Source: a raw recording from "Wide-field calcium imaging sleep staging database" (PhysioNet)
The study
A collection of GCaMP recordings of 12 mice at 16.81 Hz, scored by the authors in 10 s epochs as wake, NREM, REM or artefact, apparently to relate cortical calcium imaging to sleep stage.

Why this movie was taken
It is one recording of many, not chosen for what it shows; this minute was picked to hold a change of scored state if there was one. The authors scored 0-30 s as NREM sleep and 30-60 s as awake, in 10 s steps, so the exact moment of any change is not known. No stimulus or treatment is mentioned. One panel shows live widefield GCaMP (calcium) signal over the whole dorsal cortex, front apparently up, as processed by the authors. Mid-grey is baseline, white +1.4%, black -1.4%; outside the brain is black. Single cells are not resolved. The whole-brain mean appears to have been removed, so shared slow waves are hidden and regions can look opposed. There are 504 frames over 60 s (about 0.12 s each), each the mean of 2 and enlarged 4-fold. Contrast is fixed throughout. Scale, genotype and GCaMP-expressing cell type are not stated.

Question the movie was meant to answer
How is relative calcium signal distributed across the dorsal cortex over this minute, and does its pattern or timing differ between epochs scored as different states?

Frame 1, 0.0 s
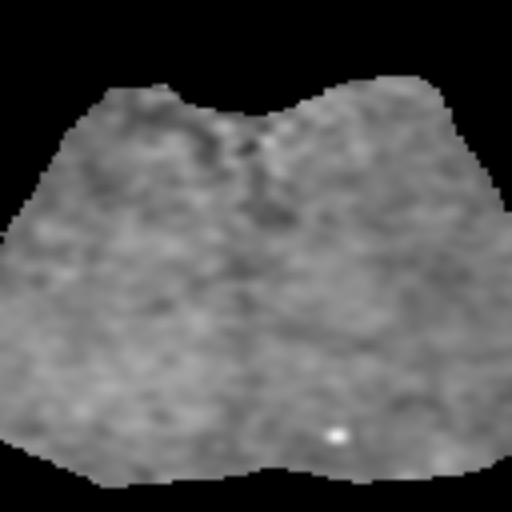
The dorsal cortex of a mouse in scored NREM sleep sits close to its own average here, with no region strongly engaged relative to the rest. The sheet comprises paired hemispheres, with frontal and motor areas toward the nose, somatosensory cortex further back and laterally, retrosplenial cortex along the posterior midline and visual cortex behind. GCaMP brightens when calcium enters active cells, so each point pools many cells and their processes.

In other work, NREM cortical and thalamic networks alternate between depolarised up states and silent down states, producing slow waves that often travel across cortex. On waking, cholinergic, noradrenergic and other arousal inputs suppress that alternation, and activity becomes more area-specific. This recording probes whether such a change appears near the scored transition at 30 s, although removal of the brain-wide mean leaves only regional differences.

At this moment the frontal midline and part of one frontal area are slightly below the mean, while the posterior cortex of that same hemisphere is faintly above it. These differences are weak and patchy. One compact bright focus in posterior cortex of the other hemisphere is too isolated to read as an areal wave; it could be local activity, a vessel or a surface defect. A single frame cannot itself establish sleep.

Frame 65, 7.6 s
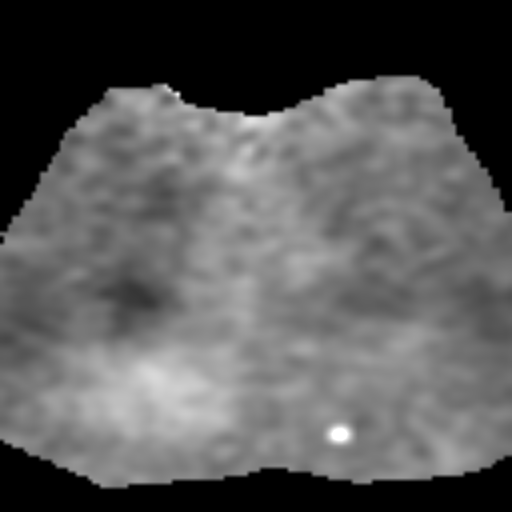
The sleeping cortex passes through a series of regional imbalances, as expected if NREM slow activity recruits areas unevenly. From about 2.3 s posterior cortex exceeds frontal cortex in both hemispheres. Paired bands across parietal and posterior somatosensory territory form by 2.6 s, hold for about two seconds and fade by 5.1 s. Within that slower rise, probable visual cortex swings faster, rising at 1.8, 2.3 and 2.9 s before one side drops into a deep trough at 3.3 s. From 7.2 s it is raised again, mainly in one hemisphere, with a relative trough just ahead of it; it dips at 7.5 s and is up again now, so this is a pulsing excess and not a steady patch.

Callosal and shared thalamic input could align the paired bands, while local differences in up-state timing could produce the later asymmetry. Rises about half a second apart lie in the NREM delta range. They alternate between visual and parietal territory without a continuous front travelling forward, and low areas may simply be less active than the removed mean.

The midline strip, bright from about 4.7 s and flickering, overlies the sagittal sinus, so blood-volume change may contribute. The compact posterior focus stays in place and dims only briefly near 3.3 s, making a vessel or surface defect likelier than a neural event.

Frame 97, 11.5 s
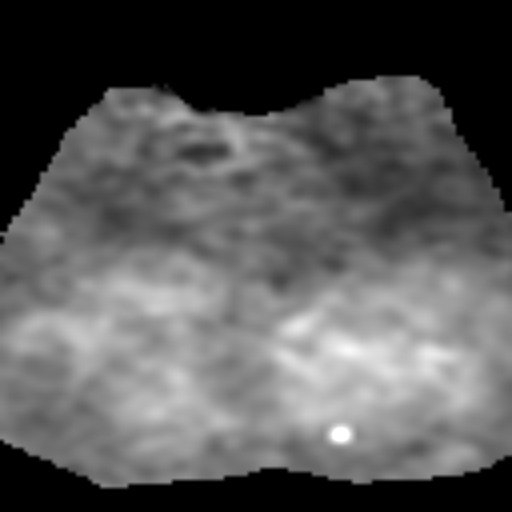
The sleeping cortex carries a long paired parietal excess with faster pulses behind it, and the two coincide now in a broad split: parietal, posterior somatosensory and probably visual areas lie above the mean and frontal-motor areas below it. The one-sided posterior excess pulses once more at 8.1-8.2 s. Paired parietal bands then rise by about 8.7 s and stay raised to the present, while posterolateral cortex on the earlier patch's side dips near 8.9-9.2 s.

Probable visual cortex brightens in steps at 10.1, 10.6, 11.1 and now, increasingly in both hemispheres, as frontal cortex falls. Rises about half a second apart, shared by the two sides, are what delta-range alternation of up and down states would produce in thalamocortical networks linked by the callosum. Frontal networks may be in a down state or simply lag the removed mean.

The frontal midline, high at 9.5 s, flickers down as the posterior excess peaks, so the brightness order is set partly by what the mean removal leaves behind. Sharp streaks recur at the same sites at 8.9, 9.5 and 11.5 s, so vessels or slight brain motion may add to the calcium signal there. Nothing here by itself signals arousal.

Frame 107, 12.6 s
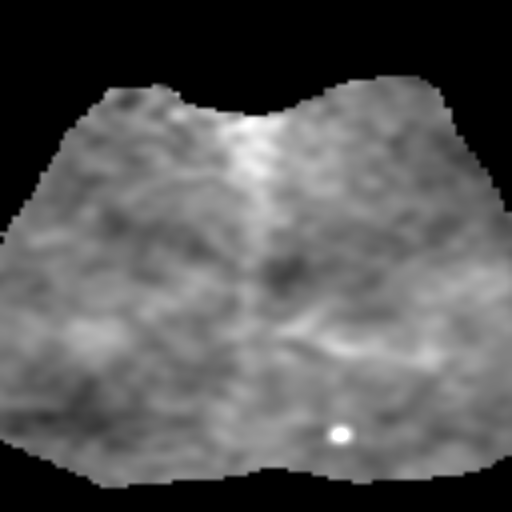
The sleeping cortex loses the visual part of its broad posterior excess, but not smoothly, and keeps a weaker parietal band on both sides. The excess weakens at 11.7-11.8 s, returns in both hemispheres at 12.0 s, then fades again by 12.3 s. This rebound continues a run of bilateral posterior rises at about 10.1, 10.6, 11.1, 11.5 and 12.0 s, close to two per second. That spacing fits NREM delta-range alternation of up and down states, shared between hemispheres through thalamus and callosum.

The midline strip does the opposite: it is bright at 11.7-11.9 s, largely lost at 12.0 s and bright again from 12.2 s. It runs narrowly along the midline, as the sagittal sinus does. A vessel carrying little of the shared calcium wave would look bright whenever the removed brain-wide mean fell, so this may be a hidden global down state rather than frontal activation.

Relative troughs remain beside the midline in one hemisphere and, now, in posterolateral cortex of the other, suggesting uneven local timing.

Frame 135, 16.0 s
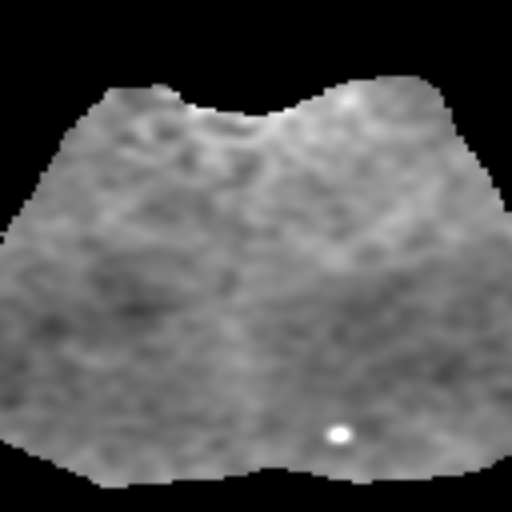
The sleeping cortex reverses its earlier front-back balance: by 16.0 s, frontal-motor and anterior somatosensory territory is above the removed mean, most clearly in the hemisphere with the fixed focus, while parietal and posterior somatosensory cortex is below it. Posterior bands fade first. At 13.7 s paired troughs appear in central somatosensory territory of both hemispheres, then soften at 14.3 s and largely even out by 14.9 s before the new split builds.

The paired troughs probably reflect a down state, or weaker drive, shared through thalamic and callosal connections. The midline strip is bright along most of its length as they appear, consistent with the sinus-contrast explanation. That explanation cannot account for the current frontal excess, which spreads well lateral to the midline after the frontal strip has faded. Either frontal networks are now more active or posterior ones have gone quieter; mean removal hides which. Such reversals fit uneven NREM recruitment and do not indicate arousal.

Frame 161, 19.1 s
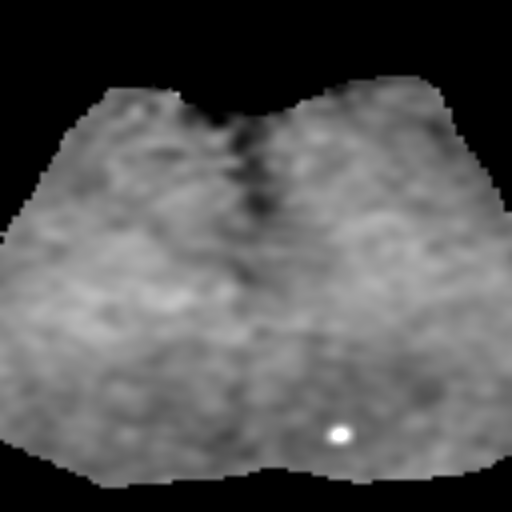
The sleeping cortex shifts its relative activity from frontal-motor areas to central somatosensory territory in both hemispheres, while visual and posterior midline cortex stays low. Somatosensory cortex on the fixed-focus side is already raised at 17.1 s and remains the stronger side through 18.6 s. At 19.1 s the excess becomes broad on both sides, now covering part of the opposite hemisphere's earlier trough. Shared thalamic and callosal drive probably recruits the paired areas, with one side leading. Fast posterior pulsing is almost absent between 16 and 20 s, so NREM-scored cortex can also be quiet in this band.

The frontal midline flickers: faintly dark at 18.0 s, clearly dark at 18.8 s, lost at 19.0 s and darkest now. Darkening during a somatosensory rise is the reverse of the earlier bright strip, and fits the sinus explanation: tissue that misses a shared calcium rise looks dark once the brain-wide mean is removed. However, a reversal within a single 0.12 s step is too fast for blood volume alone and quick even for pooled calcium. Slight brain motion is therefore a strong alternative, and the posterior midline margin also darkens briefly at 18.7 s. Hidden global up states remain possible but cannot be counted from this strip.

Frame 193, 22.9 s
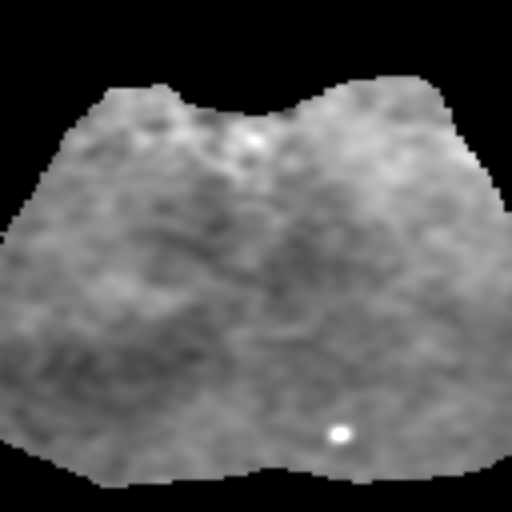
The sleeping cortex twice shifts its relative activity from central somatosensory territory toward frontal-motor areas, most clearly in the fixed-focus hemisphere. After the central excess at 19.1 s, paired troughs form in parietal and probably visual cortex at 19.7 s. By 20.4 s they reach further forward, while the excess concentrates in frontal and anterior somatosensory cortex on the fixed-focus side. The map nearly evens out at 21.0 s. Central somatosensory and parietal areas then rise on both sides from 21.6 s and peak at 21.8 s, when visual cortex also brightens and both lateral frontal margins go sharply dark for about a quarter second. By 22.3 s the excess is weaker. Now frontal cortex is raised again, with a medial central trough on the fixed-focus side and a posterolateral one opposite.

The widespread rise at 21.8 s could be a brief up state centred on somatosensory cortex. The saturated dark margins are too sharp for cortical silence and suggest that a small brain movement accompanied it, perhaps a twitch or microarousal. The paired rises probably reflect shared thalamic and callosal drive, and the present mismatch suggests that the coupling is loose. The frontal midline has gone from dark to patchily bright, but the raised cortex beside it means the sinus explanation alone is not enough here. Nothing yet separates this from NREM.

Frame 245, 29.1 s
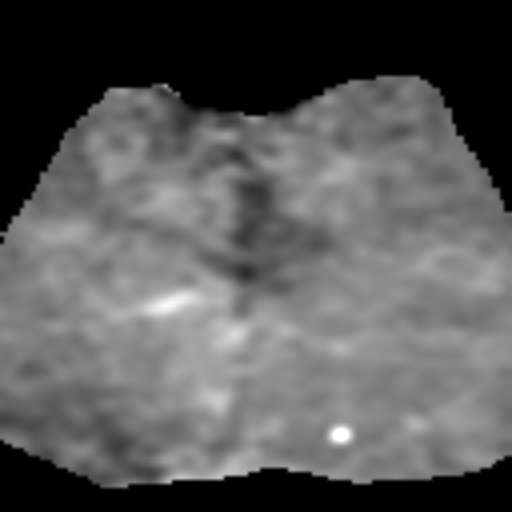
The sleeping cortex keeps returning to a frontal excess over a lower parietal-visual cortex until 28.5 s, then flips abruptly just before the scored switch to waking. The frontal excess weakens at times but comes back at 25.2, 26.7 and 28.5 s, strongest on the fixed-focus side, with paired posterior troughs beneath it at 26.7 and 27.6 s. These brief shifts still fit uneven NREM recruitment.

Between 28.6 and 28.9 s the frontal excess vanishes and somatosensory-parietal cortex rises on both sides, more opposite the fixed focus. The frontal midline darkens at the same time and deepens until now, with side branches that suggest the sinus and its tributaries; the midline was bright at 27.1 s, with a thin oblique branch. A hidden global calcium rise strongest in somatosensory cortex could both lift those areas and darken the vessels relative to tissue. However, a sharp bright streak in parietal cortex and contrast at the frontal margin also suggest brain movement, and blood-volume change may contribute. Waking often brings movement and vascular change, so this could be early arousal within a NREM-scored epoch, but paired somatosensory rises with a dark midline also occurred earlier in sleep.

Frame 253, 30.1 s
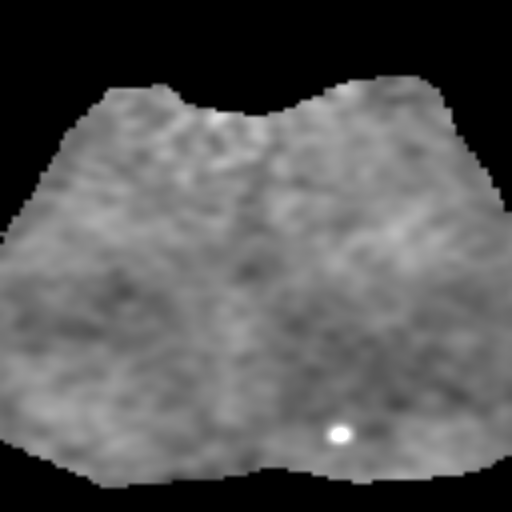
The cortex reaches the scored NREM-wake boundary without an abrupt change of map at the boundary itself. The vessel-shaped contrast deepens along the frontal midline at 29.2 s, largely clears by 29.5 s, returns at 29.9 s and is nearly gone at 30.1 s. Such fast reversals argue against blood-volume change as the main cause. The parietal streak is strong at 29.1-29.2 s and only faint at 29.6 s, and does not return with the midline at 29.9 s, so the two probably have partly different sources. The paired somatosensory-parietal rise peaks with the darkest midline at 29.2 s and has also gone by 29.5 s. Hidden global calcium rises could explain that pairing, while slight brain movement could explain the streak and the flickering frontal margin.

A slower areal change also develops. Parietal and probably visual cortex on the fixed-focus side begins falling below the mean at 29.7 s, while somatosensory cortex ahead of it rises. By 30.1 s this trough is broad, with a smaller lateral somatosensory one opposite. This resembles the earlier NREM imbalances, so the map alone does not yet show waking.

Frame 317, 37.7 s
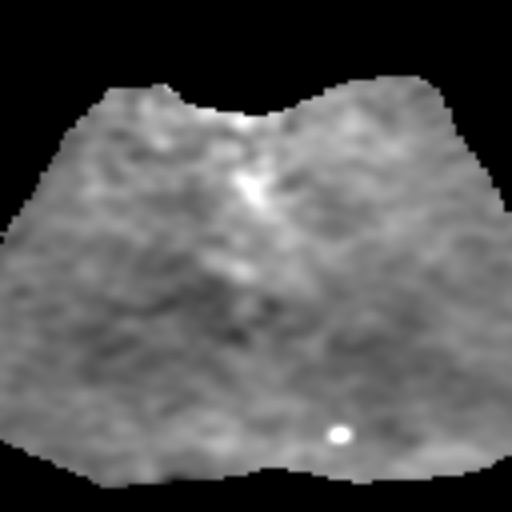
The cortex, now scored awake, takes on a new midline balance within half a second of the scored switch and largely keeps it, though the form is more vascular than areal. At 30.4 s the frontal midline and frontal margin brighten together; the strip saturates at 31.0 s, flares again at 31.7 s and is strongest near 34.1 s. It flickers, and is briefly dark at 31.4 s, but averages about half a percent above the mean up to now. Medial parietal cortex, slightly above the mean during sleep, falls below it from 30.4 s. An oblique branch appears in the hemisphere opposite the fixed focus.

In other mice, cerebral blood volume that is high in NREM falls back quickly on waking (PMC7758068); less haemoglobin would absorb less light and could brighten the sinus. The opposite shift in medial parietal cortex and the bright margin need something more, probably a small change in brain position or posture. True medial frontal activation remains possible.

Central somatosensory areas are modestly raised on both sides at 34.2 s and more faintly to 36.4 s, perhaps through body-sensory input. Away from the midline, rapid swings shared by the two hemispheres are now smaller in frontal and probable visual cortex than during sleep, as waking suppression of slow alternation would predict.

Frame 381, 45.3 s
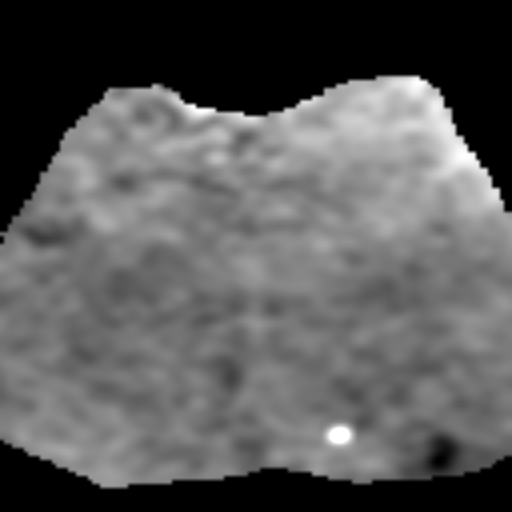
The awake-scored brain probably moves at about 38 s, and its areal map then becomes very flat. The frontal midline saturates from 38.1 to 39.6 s, flickering, as the posterior margin turns deeply dark in lobes and dark spots form in medial parietal cortex. Within about 0.3 s posterolateral cortex on the fixed-focus side drops to a saturated dark patch, which persists after the midline has recovered. Changes this abrupt, at margins and vessels together, suit a shift of the brain under the skull; the lasting patch suits tissue that did not return or pooled blood better than one prolonged neural silence.

The midline retreats toward its front end by 40.2 s, leaves a faint full-length strip at 41.5 s and is nearly lost by 42.8 s. This slower fade could be blood volume or gradual resettling. The medial parietal spots clear by 40.2 s.

From 41.5 s broad paired imbalances are weak, and the half-second posterior pulses of early sleep are nearly absent. Waking suppression of slow alternation predicts this, though NREM also had quiet moments near 17 s. The lateral frontal rise on the fixed-focus side builds over about three seconds to its present height. It could be orofacial motor activity, but it hugs the edge, so a slow shift is at least as likely.

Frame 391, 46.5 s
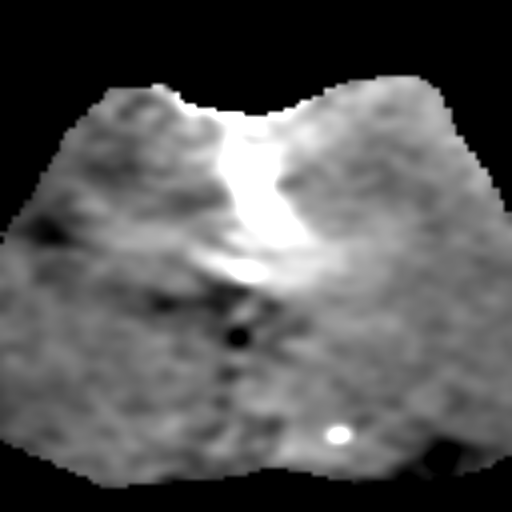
The awake-scored brain is probably displaced by a sudden body movement. The lateral frontal rise fades after 45.7 s. At 46.2 s medial parietal cortex dips beside the midline, mainly opposite the fixed focus, and the dip softens by 46.3 s. At 46.4 s medial parietal cortex drops into a saturated dark patch with extensions along probable tributaries, while the frontal margin brightens. Only in the next 0.12 s does the frontal midline saturate, in a broad, sharp-edged band that bends toward the fixed-focus hemisphere, with oblique streaks behind it, as the parietal patch breaks into dark spots.

A deep parietal trough that comes and largely breaks up in about a quarter second is too fast for neural silence read through GCaMP, and the onset is too fast for blood volume. GCaMP in medial motor cortex can rise quickly, so movement-related firing may contribute to the band. The curved border, adjoining light and dark streaks and the back-to-front order along one midline suit brain and sinus shifting or tilting under the skull better. The posterolateral dark patch spreads along the margin at the same moment, favouring tissue shift there too.

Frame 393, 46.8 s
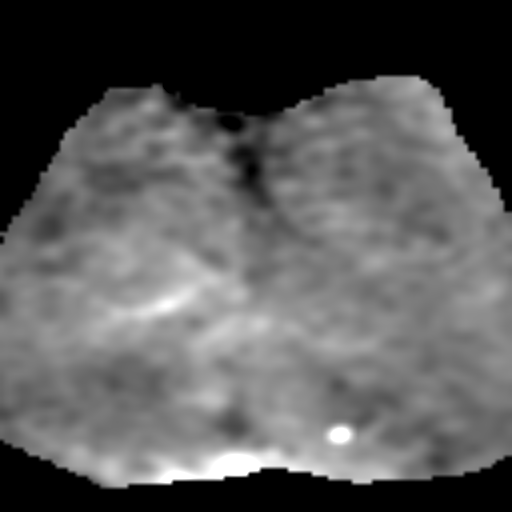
The awake-scored cortex probably rebounds from the displacement noted at 46.5 s, because its contrast reverses sign at the same structures within about 0.25 s. At 46.6 s the frontal midline band shrinks from its front end and the dark parietal spots soften. By 46.8 s the midline is a thin dark strip that keeps the bend toward the fixed-focus hemisphere, and a bright oblique streak lies where parietal spots were dark in the opposite one. The frontal margin goes from bright to dark, while the posterior margin turns from dark to bright and the posterolateral patch largely clears.

Opposite swings at the two margins suit tissue and vessels sliding along the front-back axis. Calcium clearance and indicator unbinding usually take longer than this, so medial motor firing is unlikely to explain the reversal, although temporal filtering could exaggerate the undershoot. The dark midline with a bright parietal streak recalls 29.1 s, strengthening the movement reading there. Broad areal differences remain weak.

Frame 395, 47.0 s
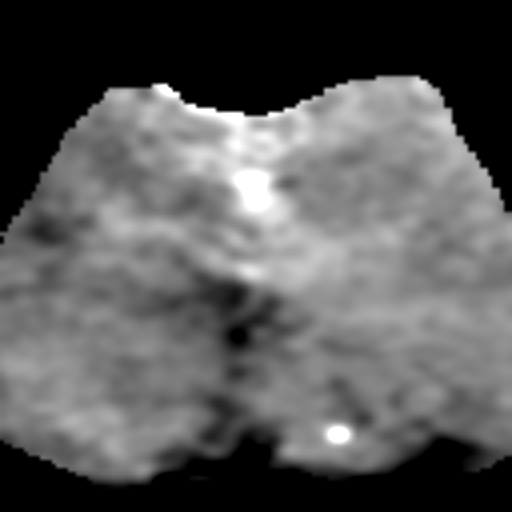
The awake-scored cortex is probably pushed back toward its 46.5 s position, since the main contrasts flip sign again within about 0.25 s. The posterior margin switches first: by 46.9 s it has gone from bright to saturated dark in scalloped lobes, the frontal margin has brightened and dark spots have formed along the parietal midline. The frontal midline only loses its dark strip at that point, then saturates bright by 47.0 s as the parietal spots deepen.

Bright, dark and bright again in roughly half a second suits a rocking brain, perhaps from a struggle or a repeated limb or body movement, though no behaviour is shown. Blood volume and GCaMP decay are both too slow to drive this alternation, although medial motor firing could add to the bright phases. The compact posterior focus barely shifts, so it may lie on the skull or window while tissue and sinus slide beneath. Areal calcium differences cannot be read reliably near the midline or margins here.

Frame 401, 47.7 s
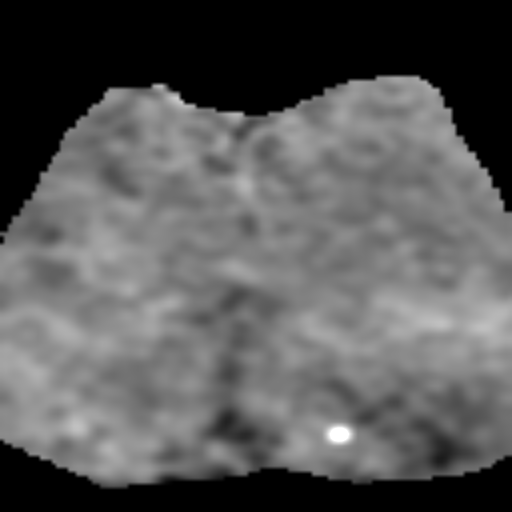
The awake-scored brain probably settles back toward its resting position after the rocking, with one smaller swing on the way. The frontal midline fades by 47.2 s, flares again at 47.4 s together with the frontal margin and darker lobes at the posterior margin, then declines until it is nearly lost now. This second flare never reverses to dark as at 46.8 s, which suits a damped movement. Bright peaks about 0.35-0.5 s apart could also reflect forceful breathing, though no respiration was recorded.

Recovery is uneven: a thin dark strip remains along the posterior midline, and the posterolateral trough on the fixed-focus side softens and spreads into probable visual cortex. Incomplete return of tissue or slower blood-volume change could explain both.

As the motion contrast clears, lateral somatosensory-parietal cortex is modestly raised on that side, more weakly opposite. Sensory feedback from the movement may drive this, but similar paired rises occurred in NREM.

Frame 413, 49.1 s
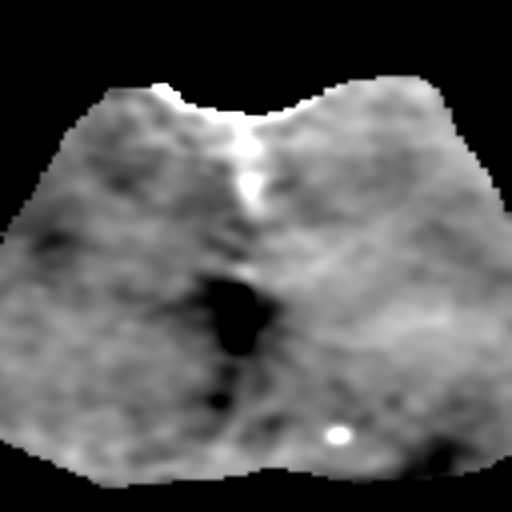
The awake-scored brain probably undergoes a second abrupt mechanical disturbance after a lull of about a second. Until 48.9 s the changes are small: the thin dark posterior midline strip weakens, and an oblique bright vessel-like streak lies opposite the fixed focus from 48.1 s, with a fainter partner. At 49.0 s the frontal midline and margin brighten first. By 49.1 s medial parietal cortex has gone deeply dark with extensions along probable tributaries, and the posterolateral patch has spread.

This parietal trough repeats the one at 46.4 s in place and shape, which points to one recurring mechanical source rather than local silencing; GCaMP is unlikely to fall so fast and deeply. The order differs, since here the frontal midline leads. Unlike at 47.0 s, the posterior margin lacks dark lobes near the midline, so simple front-back sliding fits less well. Tilt, compression or sudden venous filling during straining could contribute, and medial motor firing could add frontally.

Lateral somatosensory-parietal cortex on the fixed-focus side stays modestly raised, while the opposite side fades. That persistence could reflect sensory activity, but does not distinguish waking from NREM.

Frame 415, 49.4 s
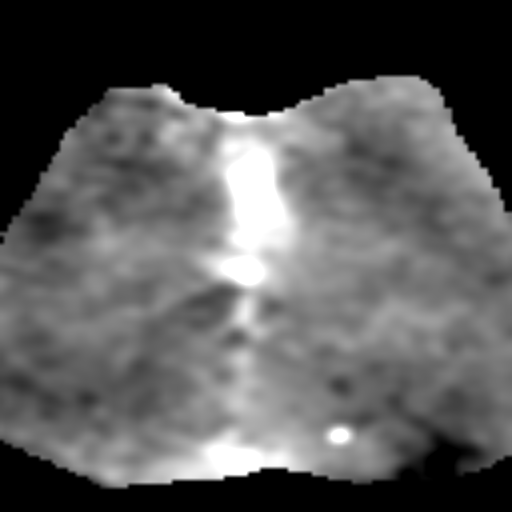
The awake-scored brain probably starts to recover from the 49.1 s disturbance, but its parts recover differently. The deep medial parietal trough breaks into two dark spots by 49.3 s and is nearly gone by 49.4 s, replaced by a thin bright midline strip. Such rapid filling strengthens the case that it was mechanical or vascular rather than neural silence. Meanwhile the frontal midline does not reverse as at 46.8 s: its bright band broadens and reaches backward as the frontal margin fades, and the posterior midline margin saturates bright.

This nearly full-length strip follows the sagittal sinus. Tissue tilting or changing shape, or the sinus emptying quickly after straining, would fit better than rigid sliding. A hidden global calcium fall could add to the strip, but not easily to the margin changes. The posterolateral patch stays dark, so its recovery is separate or slower.

The raised lateral somatosensory-parietal cortex holds at 49.3 s, then largely fades, so it was not a sustained waking pattern.

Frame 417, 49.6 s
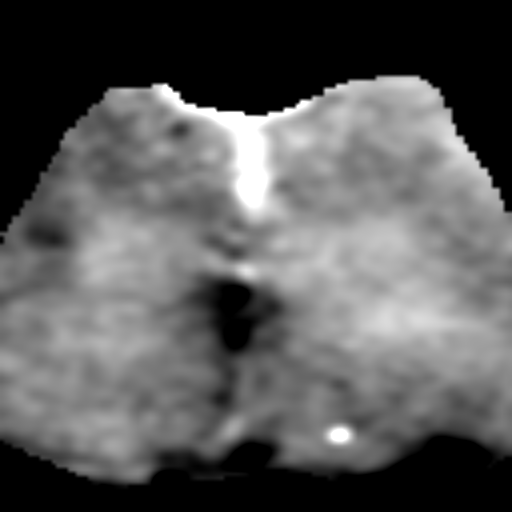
The awake-scored brain is probably rocking again, since within about 0.2 s its midline contrast reverses and then returns. At 49.5 s the frontal midline goes from saturated bright to dark, with a dark branch toward the fixed-focus hemisphere, and the posterolateral patch partly clears. By 49.6 s the frontal midline and margin are saturated bright, medial parietal cortex is deeply dark, and dark lobes line the posterior margin. The lobes bring front-back sliding back into favour, and the return about half a second after 49.1 s resembles the earlier bout, suggesting repeated movement or forceful breathing.

Somatosensory-parietal cortex jumps to about 0.8% on both sides in the single 0.12 s step at 49.5 s. Opposite the fixed focus nearly all of it is lost in the next step, together with a sharp streak that is probably a displaced vessel. A rise and fall that brief is hard to obtain from pooled GCaMP, so on that side it is probably mostly motion, or a shared signal exposed by mean removal. On the fixed-focus side the excess falls only to about 0.5% and survives the flip, so part of it may be calcium entry driven by sensory feedback from movement, though blood volume or residual motion could contribute.

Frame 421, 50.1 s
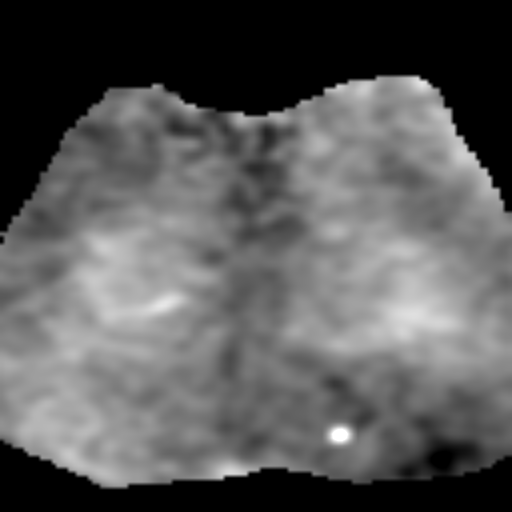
The awake-scored brain probably goes through another, slightly weaker cycle of the rocking. The medial parietal trough fills first, breaking up by 49.7 s as the bright frontal midline band pulls back from the front margin. The band shrinks to two midline spots by 49.9 s, and the midline is nearly level by 50.0 s as the posterior midline margin brightens. The frontal midline is now mottled and moderately dark. This order resembles 49.1-49.5 s with a somewhat shallower reversal, favouring a repeated movement over independent neural events. The curved streak opposite the fixed focus returns as the midline darkens, supporting a displaced vessel.

Paired somatosensory-parietal cortex weakens until 49.9 s, then rises on both sides to about 0.5%. Sensory feedback from movement could recruit it, and a hidden global calcium rise could darken the sinus, but vascular or residual motion effects remain possible. The posterolateral trough shrinks yet persists, so displacement there may be incompletely recovered.

